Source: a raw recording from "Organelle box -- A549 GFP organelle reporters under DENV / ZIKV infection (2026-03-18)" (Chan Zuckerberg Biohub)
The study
Live human A549 lung adenocarcinoma cells, each well carrying one GFP-tagged organelle marker, were imaged in 3D every 6 h on a spinning-disk confocal in two uninfected wells, a dengue-virus well and a Zika-virus well. The collection allows organelles and cell shape to be compared across these conditions.

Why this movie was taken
It is one of several fields from dengue well C2 with the TOMM70 marker; nobody chose it for what it shows, and it may be uneventful. Two grey panels show the same field. Left: GFP-tagged TOMM70 (mitochondrial outer membrane), a maximum projection that may not span the whole cell depth, gamma 0.7, fixed contrast; the brightest parts can saturate. Right: label-free phase reconstructed from brightfield, one plane. Scale 0.353 µm per pixel. Only 4 frames, at 0, 6, 12 and 18 h after the first; filming began a few hours after virus was added, dose not given. No channel reports which cells are infected. Cells can move, divide or detach unseen between frames. Bleaching, drift and focus are uncorrected. Fields of one well may overlap and are not independent replicates.

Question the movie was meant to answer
Do the mitochondrial network and the shape, number or appearance of cells in a dengue-exposed well change over 18 h, and if so, how?

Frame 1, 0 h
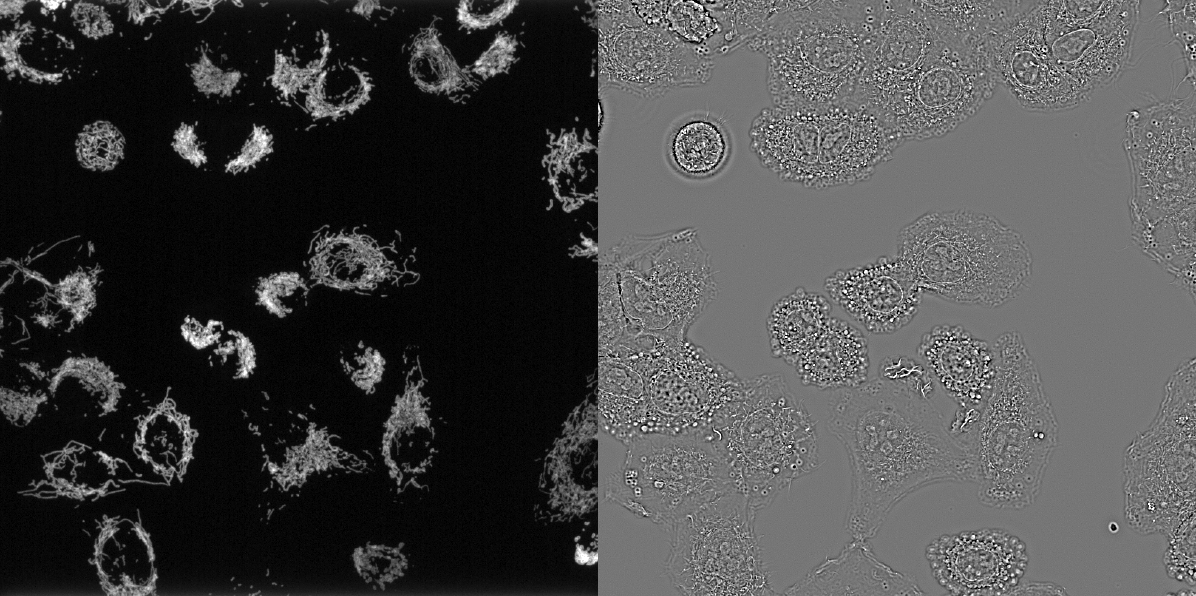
These A549 cells are lung epithelial-derived cancer cells whose mitochondria carry GFP on TOMM70, an outer-membrane receptor that hands chaperone-bound precursor proteins to the import pore. Mitochondria constantly fuse, divide and travel along microtubules, so network shape reflects the balance of those activities. Dengue replicates on remodelled ER membranes, which contact mitochondria; in other work it has been reported both to elongate mitochondria [PMC13418484, in liver-derived cells] and to impair their fusion by cleaving mitofusins [PMC4696832, in A549 cells]. The experiment asks whether either change, or cell damage, emerges over 18 h.

At this first time point, most cells are attached and spread, in loose islands with open space between them. Their mitochondria are mostly threadlike, crowding around the dark nucleus as rings or crescents, with long tubules reaching the periphery in some flat cells. One cell, about 18 µm across, has rounded up and holds its still-tubular mitochondria in a spherical basket, which suggests mitosis, although rounding before detachment is possible. Beside it, two mitochondrial crescents flank paired nuclei, probably recently divided daughters or a binucleate cell. Several compact cells are studded with refractile beads, and some of these have dense, bright mitochondria. At the margin the beads bulge outward as spheres up to about 2 µm wide, which suggests membrane blebs, although those over the cell body could be lipid droplets or vacuoles. Uninfected wells hold similar beaded cells at this time, so the state does not mark infection.

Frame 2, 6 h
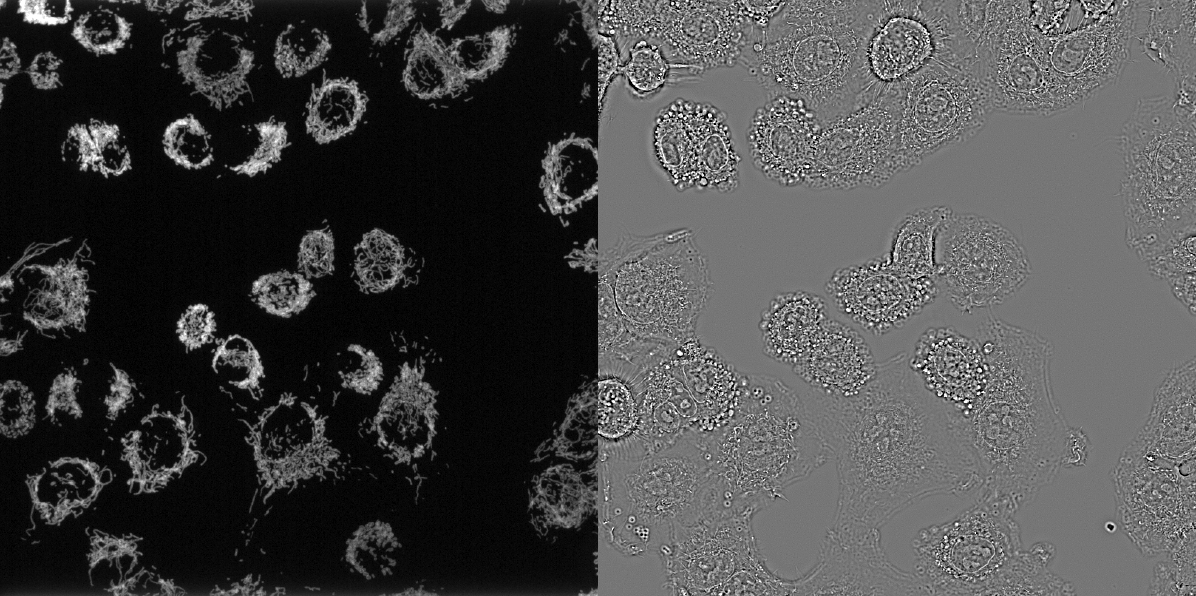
The cells are still dividing and spreading, with no field-wide mitochondrial collapse. The clearest division is at the field edge, where two rounded cells are joined by a narrow waist with a mitochondrial strand running into it, probably late cytokinesis. The earlier rounded cell has given way to an attached, beaded pair of nuclei with two mitochondrial masses split by a narrow cleft, which favours mitosis over detachment. Near it, the paired crescents have become a ring in a compact beaded cell and a crescent in a flatter neighbour, supporting recently divided daughters. Where one broad flat cell lay at mid-field, two smaller tubular networks now sit either side of a sharp cell border, probably an unseen division, although a cell could have migrated in.

Two other cells have newly rounded within a fringe of retraction fibres. Their mitochondria look short and surround a cleared centre, as expected if the spindle and chromosomes exclude organelles, so mitosis is likelier than early damage. In several compact beaded cells, mitochondria have shifted from crescents toward rings or covers over the nucleus, likely as microtubules reorganise. Most networks remain threadlike, so neither widespread fragmentation nor marked elongation is evident; early, weak or absent infection would all fit.

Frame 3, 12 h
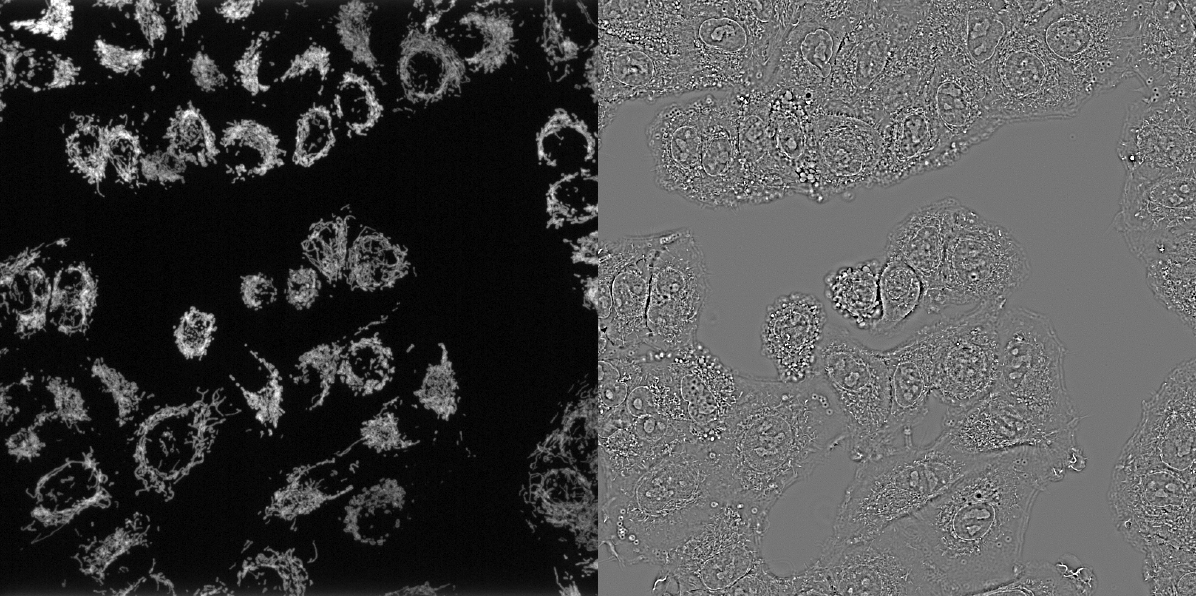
The cells keep multiplying and are now knitting into sheets, the opposite of a virus-driven collapse; cells cover about 74% of the field, against 64% at 6 h and 57% at the start. The rounded cells of 6 h have given way to attached, nucleated cells at or near their sites, which favours mitosis over early damage, although individual fates were not followed. The upper beaded pair has flattened into a continuous island and two beaded cells lower down have also spread, so the compact, beaded state is at least partly reversible; a strip of beads persists within the island. At mid-field, one beaded cell has been replaced by two smaller ones pressed together, probably its daughters; the small cell beside them has spread and its mitochondria have fanned into long tubules along the border with its neighbour.

Lower down, about four smaller cells lie where two broad flat cells spread at 6 h, and another neighbour appears to have joined them, so the cluster has probably grown by both division and migration. Their mitochondria are drawn into caps and tapering tails, probably along microtubules as the cells polarise or squeeze together. One formerly beaded cell carries shorter, thicker mitochondria around its nucleus, which could mean local fission, but most networks remain threadlike. No uniform elongation or fragmentation has emerged; infection could still be sparse, early or absent.

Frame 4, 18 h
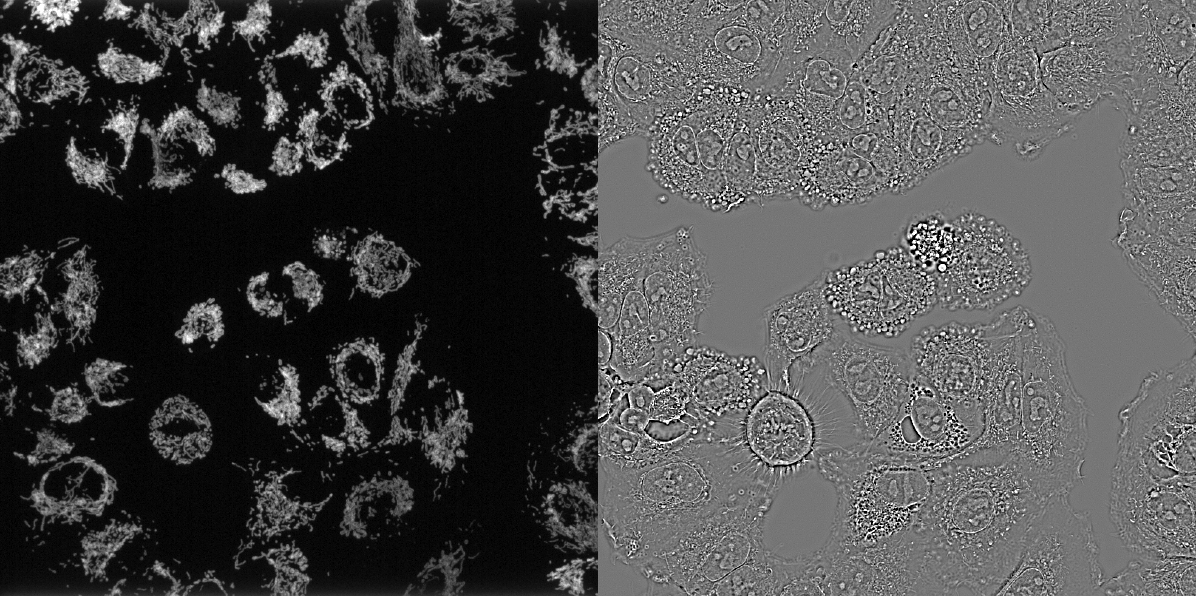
Cells are still dividing, but some now show a new change: their cytoplasm has filled with vacuoles. Two cells in the lower cluster, at or near sites held by flat cells at 12 h, have a honeycomb of small pits packed around the nucleus, and one also has a clear compartment about 10 µm long pressed against its nucleus. Their mitochondria thread between the vacuoles without collapsing. Swollen ER or endosomes, or fluid uptake, could produce this; Zika infection has been linked to ER-derived vacuoles in other cells [PMC9555206], but nothing here identifies their origin. Sharp-edged clear spaces in the left sheet could be large vacuoles or gaps between cells.

A broad flat cell in the lower-left sheet has rounded to about 23 µm within retraction fibres. Its crowded mitochondria surround an elliptical clearing about 15 by 6 µm, with a band of dense grains across it in phase, probably a metaphase plate.

At mid-field, one flat cell is now beaded yet keeps its tubular basket; where its neighbour stood is a small, densely refractile cell with punctate mitochondria, perhaps a shrinking, dying cell or one that moved in. The two small cells beside them now form one beaded body with paired nuclei. Beads have strengthened in the upper island, while another mid-field beaded cell has flattened. Vacuoles like these were not seen in three uninfected fields, but beading was, and without an infection marker dengue cannot be assigned as the cause.

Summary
A549 mitochondria fuse, divide and travel along microtubules, so their TOMM70-labelled outline follows fission-fusion balance, cell shape and the cell cycle. At 0 h, islands of attached cells carried mainly threadlike perinuclear networks, and one rounded cell held a tubular basket. By 6 h an attached pair of nuclei with two mitochondrial masses occupied that site, favouring mitosis; another rounded pair was joined by a narrow waist, probably late cytokinesis, and other cells had rounded on retraction fibres. By 12 h attached cells held most of those sites, cells were knitting into sheets, several beaded cells had flattened, and mitochondria formed caps and tails in cells squeezed between neighbours. At 18 h another cell had rounded around a probable metaphase plate. Two cells in the lower cluster had newly filled with perinuclear vacuoles, beading had strengthened again, and one small, densely refractile cell had punctate mitochondria. Proliferation and spreading thus continued while some cells changed state. Widespread mitochondrial collapse and mass detachment were not seen.

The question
Partly. Cells became more numerous in view and more confluent, covering about 57, 64, 74 and 81% of the field at the four times, mainly through probable division and spreading, though migration across the field edge may contribute. Three uninfected fields also filled in, by 14 to 28 percentage points. Beading fell at 12 h and rose at 18 h, but uninfected cells bead too, and focus of the single phase plane may affect how strong it looks. Perinuclear honeycomb vacuoles appeared in two cells at 18 h; none were seen in the three uninfected fields, and one similar cell was found in another field of the dengue well. Mitochondria became short or punctate in a few cells, while most kept threads. A measure of thread continuity fell about 14% over 18 h and about 12% in two of three uninfected fields, so the small overall decline is not specific to this well. No uniform elongation or fragmentation developed. Whether dengue caused any change is not answered: infected cells are unmarked, few cells vacuolated, and fields of one well are not replicates. Six-hour gaps also hide fates.

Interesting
1. Two cells became vacuolated between 12 and 18 h while mitochondria still threaded between the vacuoles. They may be swollen ER or endosomes, from infection, stress or fluid uptake. Sure of the change, unsure of its origin and cause. Test: ER and endolysosomal markers with frequent imaging, then dengue antigen staining, in infected and uninfected wells.

2. Rounded cells differ: the 0 h cell, about 18 µm across with few fibres, kept long threads throughout, whereas fibre-ringed rounded cells at 6 and 18 h packed mitochondria around a cleared centre. They may be at different mitotic stages, or the 0 h cell may be only loosely attached. In other work CDK1 phosphorylates DRP1 at Ser616 to promote fission [PMC7998912]. Low confidence, with few cells and overlapping mitochondria in projection. Test: a chromatin marker, DRP1 phospho-S616 staining and minute-scale imaging.

3. Two small mid-field cells divided by a sharp border at 12 h were replaced by one beaded body with paired nuclei flanked by mitochondrial crescents at 18 h, much like the upper pair at 0 h. Siblings may have tightened together, cytokinesis may have reversed, or the border may lie outside the phase plane. Low confidence. Test: a membrane marker, 3D stacks and lineage tracking, then dengue antigen staining to see whether siblings share infection.

